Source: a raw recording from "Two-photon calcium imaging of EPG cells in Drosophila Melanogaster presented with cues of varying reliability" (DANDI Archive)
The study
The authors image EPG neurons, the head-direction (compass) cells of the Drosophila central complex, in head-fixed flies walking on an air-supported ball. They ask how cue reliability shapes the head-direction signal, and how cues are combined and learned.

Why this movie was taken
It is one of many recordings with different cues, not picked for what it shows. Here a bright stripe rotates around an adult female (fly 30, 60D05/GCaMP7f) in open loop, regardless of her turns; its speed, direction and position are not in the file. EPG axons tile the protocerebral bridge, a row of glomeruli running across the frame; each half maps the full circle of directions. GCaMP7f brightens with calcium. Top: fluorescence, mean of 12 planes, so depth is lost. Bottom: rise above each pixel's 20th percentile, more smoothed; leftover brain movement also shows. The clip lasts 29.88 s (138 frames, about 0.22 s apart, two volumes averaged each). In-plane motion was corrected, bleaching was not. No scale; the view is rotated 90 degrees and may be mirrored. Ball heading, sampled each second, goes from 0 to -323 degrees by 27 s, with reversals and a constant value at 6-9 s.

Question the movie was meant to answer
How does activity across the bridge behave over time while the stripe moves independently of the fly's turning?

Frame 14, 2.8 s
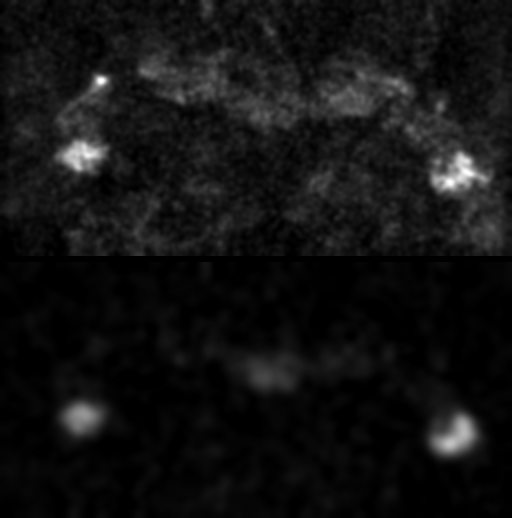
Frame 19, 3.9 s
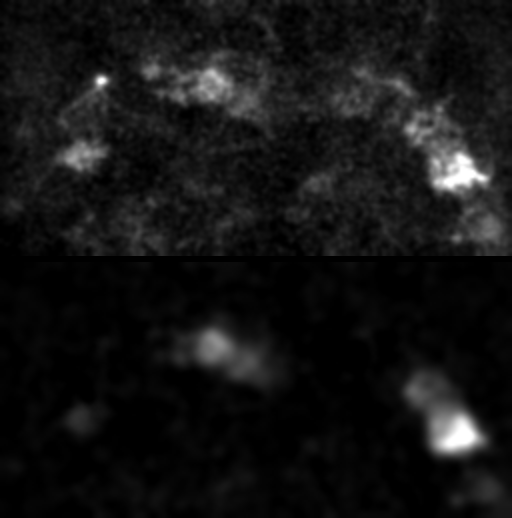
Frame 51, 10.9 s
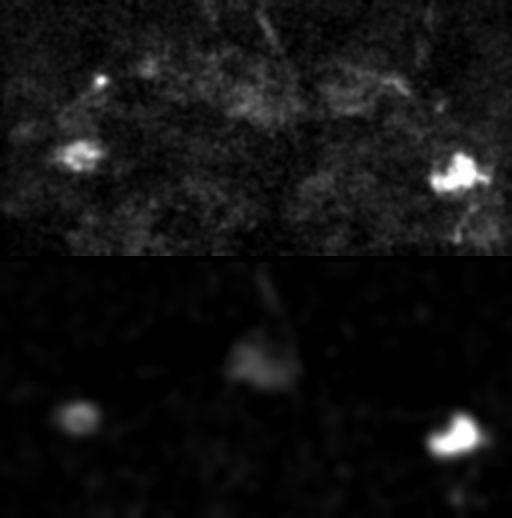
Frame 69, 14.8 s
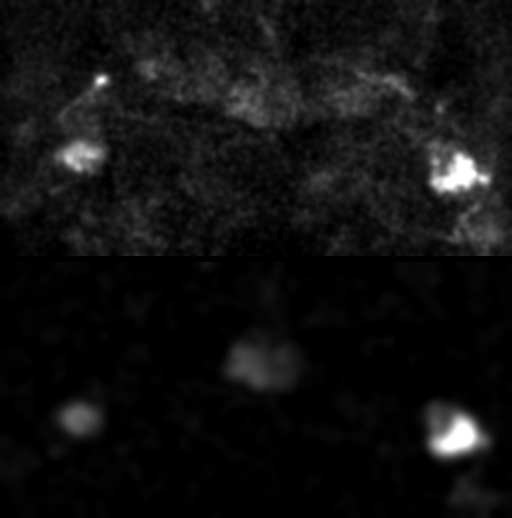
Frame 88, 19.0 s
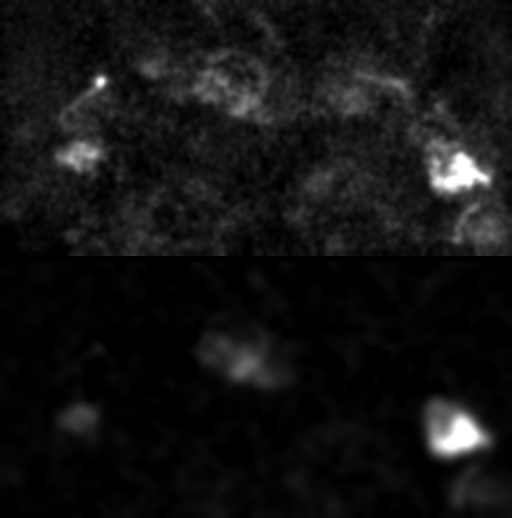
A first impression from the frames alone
This glomerulus seems to fill in a repeatable internal order: a lateral crescent first, the medial part later. Seen in frames: in the close-ups this glomerulus first appears as a crescent or L along its outer and lower border (2.8, 6.8, 10.9, 14.4, 26.4 and 29.9 s). The upper-medial corner is dimmer then, and fills over the next half second or more (3.3-3.9, 14.8-15.3, 18.8-19.6, 27.3 s). The next medial glomerulus lights last. The notes treat this site as one unit. Inference: EPG neurons sharing this glomerulus, or a neighbouring glomerulus merged with it in projection, may be tuned to slightly different headings, so heading order may continue below glomerular scale. This would also lengthen the apparent dwell of 1.5-2 s. Alternatives: dense bright arbor simply crosses display threshold first, or two glomeruli overlap in depth. A display artefact fits less well if the two parts differ in timing as well as brightness.

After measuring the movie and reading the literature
Bridge-end patch lights in two ordered parts
In one fly, the bright patch at one end of the brain's compass contains two areas that light about 0.3 to 0.4 seconds apart on every lap, most likely because two neighbouring compass units overlap in the flattened image.

The test that would decide what this patch is, looking at single planes, cannot be run: the files hold only the mean of 12. The reversal test also failed to decide, because the bump in this fly almost never moved backwards with the patch active. What follows is one patch in one fly.

EPG neurons carry heading into the protocerebral bridge, where activity passes from glomerulus to glomerulus. The reader noticed that the outermost patch on the right does not light as one block. That is correct. With unsaturated pixels, each region scaled to its own range, the upper-medial corner rises after the crescent in 7 of 7 laps (mean 0.39 s) and falls after it in 8 of 8 (0.27 s). With the second movie of this fly the counts are 14 of 14 and 15 of 16. A dim region crossing a display threshold would fall early, so that reading fails. Plane-by-plane scanning could add 0.11 s at most. 'Lateral first' is too broad, since a lateral tip also rises late.

Along a line through the patch, preferred phase forms plateaus at 0, 23-28 and 76-89 deg, with response dips at both borders. Without the corner, the jump to the next unit takes 0.82-0.91 s, about twice several neighbouring steps. Removing some of the crescent's light brings the corner to 38-49 deg. My inference, about 55%, is that a neighbouring glomerulus partly overlaps the outermost one in the projection, an alternative the reader named. Averaging planes could by itself produce this appearance.

Several measurements go against it. In the main movie a shifted copy of the crescent fits the corner as well as a mixture, although the mixture does better in the second movie. The left outermost step is also long, and the left outermost patch has its own internal offset, -29 and -38 deg at its medial edge, without a response dip. Fly 66 is weaker support than I first wrote: borders there are gradual. Sub-glomerular tuning therefore stays open at about a quarter. Lag in time shortens with bump speed while lag in phase does not (30 crossings), which favours a tuning difference over a fixed delay, but the result depends partly on two unusual events.

The nearest work opened, PMC9477501, gives the wedge-to-glomerulus map. The source paper's passages divide the bridge into 25-40 ROIs without discussing order inside a glomerulus. The practical point is modest: in this fly the patch should not be treated as one unit, and part of its long dwell is two successive signals.

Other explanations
1. Real sub-glomerular tuning: EPG cells sharing a glomerulus prefer headings about 25 deg apart (about 28%). For: own plateau below a normal step; equal fit of a shifted copy in the main movie; internal offset in the left outermost patch too, repeating at r = 0.995 over 208 px, same fly. Against: response dip at the border; the patch is larger than its neighbours; mixture fits better in the second movie. The left offset could be spill from its neighbour.

2. Only mixed light from crescent and next unit, no separate compartment (about 10%). For: mixture R2 = 0.84-0.85 against 0.65 for the crescent alone. Against: a plateau with its own local brightness maximum.

3. Fixed time lag, from slower calcium or a different arbor (about 7%). The reversal test could not settle this: 0 backward steps in the main movie, 6 in the other, 3 with the patch active; the single backward fall gave 0.00 s, neither a fixed lag nor a clear sign change. Speed test (30 crossings): time lag falls with speed (rho = -0.42, p = 0.02), phase lag does not (rho = 0.01), which favours tuning, but neither rises nor falls alone reach significance and the backward event and the outlier are included.

4. Display threshold, saturation, drift or scan timing as main cause: excluded by normalised unsaturated traces, late falls, split-half repeat and the 0.11 s limit.

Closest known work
Nearest: PMC9477501 (Hulse 2021; opened, passages read). EPG cells carry the bump from ellipsoid body wedges to bridge glomeruli, the two sides shifted by 22.5 deg. Same: ordered glomerular map. Different: no timing inside a glomerulus in the passages read.
PMC5440168 (Turner-Evans 2017; opened, passages read): each EPG neuron is put in one of 16 wedges and one glomerulus, R60D05 line; no sub-glomerular imaging in those passages.
PMC11537979 (Noorman 2024; opened, passages read): continuous compass from few neurons; 32 ROIs in the ellipsoid body, not the bridge.
PMC12321575 (source; opened, passages read): 25-40 bridge ROIs, no report of this.
PMC8270923 (not opened, search abstract only): different presynaptic activity within single olfactory glomeruli of Xenopus.
Left as new: under the preferred explanation nothing beyond a note on how this patch should be segmented; only sub-glomerular tuning, unproven here, would be new.

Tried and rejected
- Late threshold crossing of a dim region: rejected; falls are late in 15 of 16.
- Saturation: rejected; never-saturated pixels used.
- Plane-timing skew: too small.
- Reversal test, fly 30: inconclusive.
- Positive control in fly 66: order of two neighbouring outer regions correlates with bump velocity (+0.26, -0.47; phase sign mirrored between movies), so the method sees reversal only weakly.
- Speed test: leans to tuning, not decisive.
- Three-component NMF did not decide between mixing and tuning.
- Withdrawn from the first version: fly 66's 'flat' outermost glomerulus (SD 1.8-3.9 deg) was measured in a box starting below the border, so it was partly chosen to be flat. The unboxed line shows a plateau with a gradual border on the right. On the left the outer patch tapers over about 10 rows in one movie and much less in the other, so fly 66 is weak evidence.
- Corrected: the left outermost patch of fly 30 does keep internal order once its border with the next unit is excluded.

